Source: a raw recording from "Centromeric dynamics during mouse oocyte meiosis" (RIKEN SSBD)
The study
A collection of confocal time-lapses of mouse oocytes on SUMO, PIAS ligases, Sgo2 and PP2A at centromeres, and on centromeric cohesion.

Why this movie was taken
It is one of four listed recordings of oocytes expressing mNeonGreen-PIAS(dn)-Rec8f(nc)-CENP-C, a dominant-negative PIAS tethered to kinetochores through what is, by its name, a non-cleavable Rec8 fragment. Four companion recordings use the version named as cleavable. Left panel: green is mNeonGreen on the fusion, magenta is H2B-mCherry (chromosomes), in a maximum projection of 10 planes 2.6 µm apart, so depth is lost. Right panel: transmitted light, middle plane only. 0.119 µm per pixel, 30 µm field. 161 frames, about 5.86 min apart, 0 to 937.1 min from the first frame; the meiotic stage at that frame is not recorded, and no treatment time is given. Smoothed, gamma 0.8, one fixed contrast per channel for this movie, so a weak channel may show mostly background; bleaching is uncorrected. Jumps of the whole field are probably re-centring. This is raw data not selected for an event.

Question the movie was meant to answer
Where is the fusion signal over time, and how do the chromosomes behave in an oocyte carrying the non-cleavable version?

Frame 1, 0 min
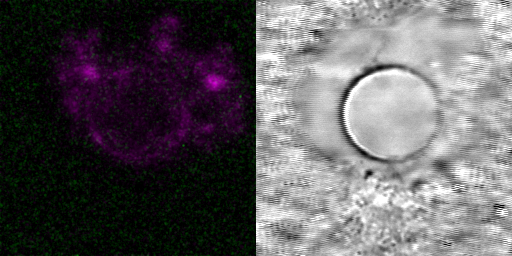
This mouse oocyte is still in prophase I, with its nucleus, the germinal vesicle, apparently intact. A smooth nucleolus about 11 µm across sits in a clear, organelle-free nucleoplasm surrounded by granular cytoplasm. H2B-mCherry shows decondensed chromatin, partly rimming the nucleolus and gathered into a few brighter masses, probably clustered pericentromeric heterochromatin. No individual bivalents are resolved.

When meiosis resumes, the nuclear envelope breaks down, chromosomes condense and a spindle aligns the bivalents. From other work, Rec8 cohesin holds each bivalent together. At anaphase I separase cleaves arm Rec8, while Sgo2–PP2A protects centromeric Rec8, so sister chromatids stay paired until meiosis II. PIAS ligases promote SUMO attachment, which may regulate this centromeric machinery.

The fusion uses CENP-C to place dominant-negative PIAS at kinetochores. The Rec8 fragment is presumably a separase-sensitive linker: the cleavable version would release PIAS(dn) at anaphase I, whereas this one should retain it. The linker need not itself tie chromatids together, so the test is probably whether persistent local interference with SUMOylation alters segregation or later cohesion.

For now, mNeonGreen forms no convincing centromeric foci above background speckle. The fusion may be scarce, not yet accumulated, or too dispersed to detect.

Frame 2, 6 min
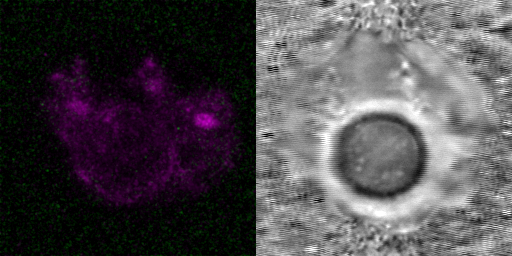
The oocyte is still holding in prophase I, and I see no step toward nuclear breakdown in these six minutes. The nucleolus remains a single round body in clear nucleoplasm. Its switch from pale to dark with a bright halo is a change of focal plane, so neither its new appearance nor its slightly smaller outline shows that it is dissolving.

The chromatin supports this: H2B-mCherry keeps the same arrangement, with a faint shell around the nucleolus and brighter masses beside it, all displaced together. The brightest mass looks a little denser, but one projection cannot separate early condensation from a shift in the sampled depth. In other mouse oocytes, the nucleolus disperses as Cdk1 activity rises around envelope breakdown, so its persistence suggests that Cdk1 activation is still incomplete here.

mNeonGreen still forms no foci on the chromatin, leaving kinetochore loading of the PIAS(dn) fusion undetected.

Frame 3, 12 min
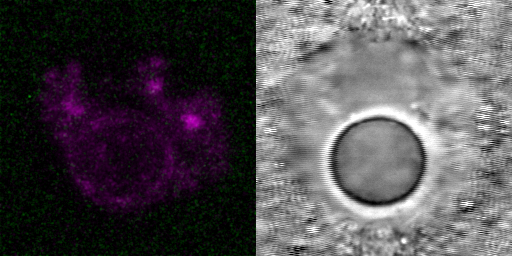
The oocyte is still in prophase I, with the germinal vesicle apparently intact: granular cytoplasm stays outside the clear nucleoplasm. The nucleolus, now sharply focused, is smooth and again about 11 µm across, supporting the earlier reading that its smaller outline was a focus effect and not the start of disassembly.

The chromatin has rearranged modestly. The brightest H2B-mCherry mass lies over 1 µm closer to the nucleolus, while the other masses moved much less and the faint perinucleolar shell kept its form. Slight nuclear rotation could produce this unequal shift in projection. In other mouse oocytes, cytoskeletal forces also jostle the nucleus and its chromatin during prophase. Early condensation is another possibility, since the mass on the near side of the nucleus looks a little tighter, but no threads or separate bivalents have emerged to support it.

PIAS(dn) fusion is still not detectable at centromeres; mNeonGreen remains scattered speckle without chromatin-associated foci.

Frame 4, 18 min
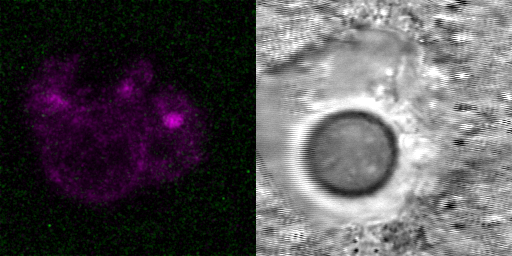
The germinal vesicle contents are still being jostled, but the oocyte has not clearly left prophase I. The nucleolus and its faint H2B-mCherry shell have moved together by about 3 µm, consistent with whole-nucleus displacement or field re-centring. The chromatin masses kept less strictly to that movement: relative to the nucleolus, the brightest one has drifted back outward by about 0.7 µm, while a neighbour has come about 1 µm closer. This partial reversal weakens the idea that the earlier approach was directed condensation and favours nuclear rotation or local jostling.

The nucleolus remains round and about the same size, and its thicker edge reflects defocus. Irregular texture now lies beside it, where the nucleoplasm looked smoother. That could be the nuclear envelope beginning to fold, an early step toward breakdown, or simply envelope and cytoplasm at a different depth. Chromatin remains diffuse, without separate bivalents, and mNeonGreen shows no centromeric foci.

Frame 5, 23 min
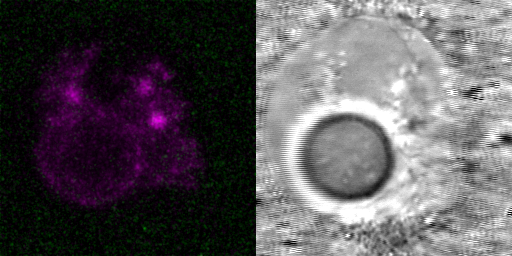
The germinal vesicle is still intact, and its chromatin is moving inside it. A smooth, nearly continuous arc now separates clear nucleoplasm from granular cytoplasm, which argues against the envelope folding I raised at 18 min. Refractile patches within the nucleoplasm coincide with H2B-mCherry masses, so much of that texture is probably chromatin crossing the imaged plane.

The nucleolus keeps its size and shifts by less than 1 µm. Relative to it, the brightest mass moves inward by about 1.3 µm, while its neighbour and the mass on the far side travel about 2.5–3 µm the opposite way. The first two therefore lie about 4 µm apart instead of nearly 7. Opposite movements like these suggest the nucleus is rolling, with chromatin at different depths sliding past in projection, although local chromatin stirring could contribute. Because the chromatin remains diffuse, this apparent convergence is not evidence of bivalent condensation.

mNeonGreen still shows no centromeric foci.

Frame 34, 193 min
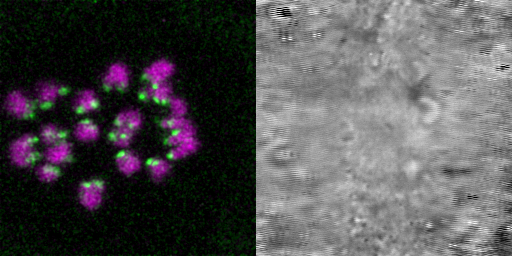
The oocyte has left prophase I and is in prometaphase I. The nucleolus was still full-sized at 53 min, smaller at 59 min and gone by 64 min, when the nuclear region also shrank and the chromatin condensed. That dates germinal vesicle breakdown to about 59–64 min. A tangled mass then resolved over the next hour or more into compact bodies about 2.5–3 µm across. Roughly 17–20 can be counted at 193 min despite overlap, so most are probably bivalents (mouse oocytes have 20).

PIAS(dn) fusion became clear at the chromosomes at 70 min, one frame after the nucleolus vanished, and strengthened until about 100 min. Diffuse mNeonGreen did not rise then. In five companion oocytes foci also appear around breakdown, although its time varies by about an hour, so centromere loading follows breakdown better than it follows time for translation. Probably the envelope or the prophase state had kept the fusion from centromeres. Many bodies carry two foci, as expected for the two homologous centromere pairs of a bivalent.

The foci often face the group's interior, with arms outward. In other mouse oocytes, bivalents form such a belt around the young spindle before biorientation; a similar arrangement is likely here, although the spindle is unlabelled. Paired foci are not consistently pulled to opposite sides, so stable biorientation is not yet evident.

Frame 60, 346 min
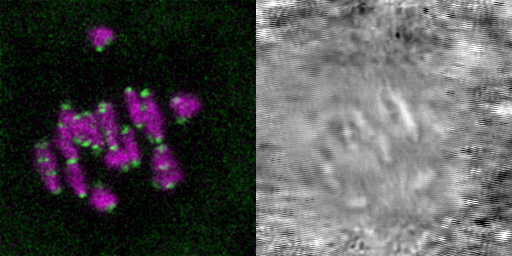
The oocyte is now in late prometaphase I: most bivalents have bioriented, but they have not congressed into a tight plate. Bodies that were compact at 193 min have become rods up to about 5–6 µm long, lying nearly parallel with mNeonGreen foci at opposite ends. Spindle microtubules, unlabelled here, are probably pulling homologous kinetochores toward opposite poles while arm cohesin and chiasmata resist, so the shared rod direction reports the spindle axis.

Congression continues: late in this interval one outlying bivalent travelled several µm to join the group within about 20 min. Others remain staggered end to end, and a compact body still sits about 6 µm beyond the group. It is probably a bivalent lacking stable biorientation, though projection leaves a univalent possible. Whether this scatter is caused by PIAS(dn) or is normal delay cannot be judged from one oocyte.

The fusion remains at kinetochores, but because homologues have not separated, its retention does not yet test the non-cleavable linker.

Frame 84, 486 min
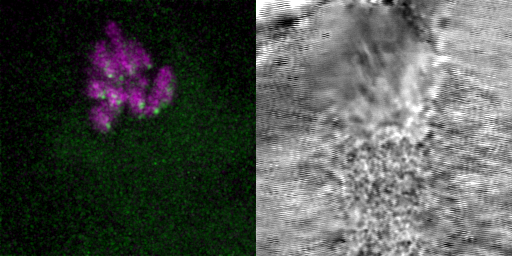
The oocyte has completed anaphase I: separase has presumably cut arm cohesin and homologues have separated into two sets. Several bivalents still lay off the main group at about 440 min and drew in only shortly before the split. At 463 min the chromosomes formed one broad assembly beside visible spindle fibres. By 469 min they were two sets about 18 µm apart, so the split took roughly one frame, with mNeonGreen leading on the poleward side of the nearer set. A dark cleft was already visible between smooth and granular regions, and the other set left the field by 486 min, so the cell surface was probably folding during first polar body extrusion. The remaining set, bordering granular cytoplasm, is probably the oocyte's own.

PIAS(dn) fusion foci persist on this set, mostly facing the cytoplasm. They had more than halved in contrast between 346 and 463 min, while homologues were still joined, so that loss cannot be due to anaphase cleavage; bleaching or slow exchange is more likely. Across the split itself there is no drop: foci are at least as strong at 469–486 min as at 463 min. In a companion oocyte with the cleavable version, foci lost about half their contrast within two frames of the split. This contrast fits a linker that survived separase.

The fusion did not block homologue separation here. Sister cohesion remains untested: the chromosomes are clustered and sister pairs are not resolved.

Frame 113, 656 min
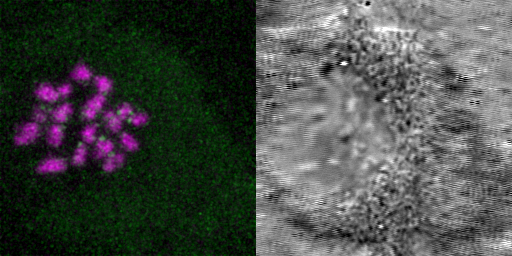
The oocyte now appears to be in a prometaphase II-like state. After anaphase I its chromosomes first drew into a tight cluster, most compact at about 510–545 min, then stretched out from about 560 min and came apart into separate condensed bodies by about 590–610 min, with no nucleus re-formed. I count roughly 18–20, about 1.5–3.5 µm long, over some 16 × 13 µm in a smooth, organelle-poor zone within granular cytoplasm, probably the second spindle's territory.

This count favours paired sisters (20 dyads expected) over wholesale separation, which would approach 40 chromatids. The smallest bodies could be single chromatids, and overlap makes limited sister loss hard to exclude.

Late in the interval, neighbours still shift by up to about 2 µm between frames, suggesting unstable attachments. About three hours after anaphase I, many mouse oocytes have a metaphase II plate. This scatter could mean failed alignment, perhaps from persistent PIAS(dn), but a plate seen end-on would also look spread in projection.

PIAS(dn) fusion foci held steady while the chromosomes were clustered, then weakened as they spread, and many bodies now lack clear ones. Overlapping foci in the cluster may have exaggerated the earlier strength. Bleaching or depth could add to the loss, so durable retention is only partly supported.

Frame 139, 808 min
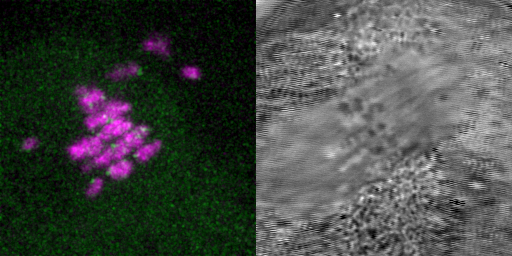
The oocyte has built a bipolar second spindle and holds most chromosomes at its equator, but single chromosomes keep leaving this metaphase II-like plate and many return. Fine fibres run through the smooth, organelle-free zone, and most chromosomes are rods lying parallel to them in a loose, staggered plate. This fits dyads under tension from both poles. The scatter at 656 min may have been partly this plate seen closer to end-on.

One body strayed at 668 min and was back by 679 min. A rod lay about 9 µm from the plate's centre at about 720 min and rejoined within 15 min. From about 740 to 775 min several bodies lay toward one pole, and by 785 min nearly all had regrouped. Since 791 min others have appeared mainly toward the opposite pole, up to 12–13 µm out. One rod left the plate edge in the last frame, moving about 2 µm with its PIAS(dn) fusion focus leading, suggesting a kinetochore pulled toward one pole.

This repeated exchange, unlike the near-synchronous split of anaphase I, leaves the plate behind. It favours unstable attachments, corrected and lost again. Small outliers, about 2 µm, could still be sister chromatids released by failing centromeric cohesion, perhaps due to PIAS(dn). Fusion foci are visible within the plate, slightly clearer than at about 700 min, so they may include newly loaded protein as well as retained fusion.

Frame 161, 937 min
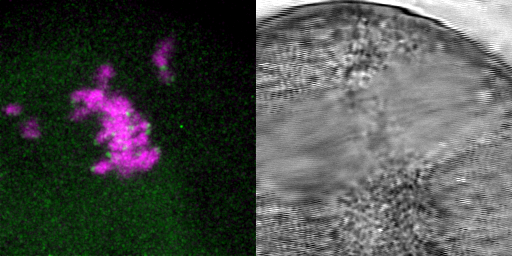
The oocyte remains in a metaphase II-like arrest: no second anaphase has split the plate, and the spindle's fibrous, organelle-free zone persists. In other mouse oocytes, Emi2 holds this arrest by restraining APC/C, which keeps separase largely inactive.

Most chromosomes still occupy the equator, now as a bent, crowded band. PIAS(dn) fusion foci dot both its pole-facing flanks, as expected for many bioriented sister kinetochores, almost eight hours after anaphase I. They have brightened modestly since 808 min, and foci also recover late in meiosis II in a companion oocyte with the cleavable version. Their presence now therefore does not by itself show retention; reloading is possible.

Alignment stays unstable. Up to seven bodies lay off the plate during this interval, mostly toward one pole at 840–880 min and toward both poles after about 890 min. Two small bodies now sit about 10–13 µm toward one pole, and one or two lie toward the other. Over the last 20 min, however, a rod about 3 µm long on the plate's edge rejoined it.

Rejoining favours faulty dyad attachments for some. The smallest outliers each carry only about 1.2–2.5% of the chromosomal H2B-mCherry, against about 5% for an average dyad, which suits single chromatids. The smallest dyads, or bodies lying between planes, could also look this faint, so loss of sister cohesion is possible but unproven.

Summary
Meiosis halves chromosome number by cutting cohesin in two steps: on arms at anaphase I, then at centromeres in meiosis II. This oocyte held in prophase I through 53 min. Its nucleolus vanished and chromatin condensed by 64 min, which dates germinal vesicle breakdown, and PIAS(dn) fusion foci appeared at 70 min. By 193 min bivalents with paired foci formed a prometaphase I group, and by 346 min most were stretched between opposite poles. Homologues separated between 463 and 469 min, and one set left the field during probable polar body extrusion.

The remaining chromosomes clustered tightly at about 510–545 min, then spread without re-forming a nucleus. At 656 min about 18–20 bodies lay scattered, favouring mostly paired sisters. From 668 min to the end, single bodies repeatedly left the group and many returned. A bipolar second spindle held most chromosomes at its equator by 808 min. At 937 min a bent plate and several outliers remained, with no second anaphase, consistent with metaphase II arrest with unstable alignment.

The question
The movie answers this partly. The fusion is undetected at centromeres until germinal vesicle breakdown, strong at kinetochores from about 100 to 230 min, and fades during late prometaphase I. It shows no further drop when homologues separate, whereas in one cleavable companion the foci lost about half their contrast within two frames of anaphase. That supports retention through anaphase I. By late meiosis II foci are also present in the cleavable companion, so their presence at 808–937 min could reflect reloading.

The chromosomes biorient, and homologues separate once, abruptly. Most sisters probably stay paired, but alignment in meiosis II is unstable. Two cleavable companions that reached meiosis II kept their chromosomes in one group, although at least one is seen nearly end-on, which would hide poleward strays. The other two non-cleavable oocytes examined gave no usable second-meiosis comparison, so this oocyte alone cannot show that retained PIAS(dn) causes the instability.

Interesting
1. Fusion foci appear within a frame or two of germinal vesicle breakdown, here and in five companions of both versions, although breakdown varies by about an hour. Kinetochore access or loading probably depends on breakdown or on the accompanying kinase activity. Confidence is good for the timing, low for the mechanism. Hold oocytes in prophase and test whether foci ever form.

2. Diffuse mNeonGreen rises gradually from about 300 min, before anaphase, in this oocyte and in a cleavable companion, so it does not report release by separase. Continued translation is likely; bleaching and changes of depth also affect it. Confidence is good for the trend, low for its cause. Photobleach single kinetochores in meiosis II to separate retained from newly loaded fusion.

3. Chromosomes leave the second-meiosis plate and return, while some small bodies sit 10–13 µm away and carry about 1.2–2.5% of the H2B signal. Correctable attachment errors and released single chromatids may coexist. Confidence is good for the excursions, low for chromatid identity. Count centromeres in chromosome spreads, and image cold-stable microtubules in both versions.

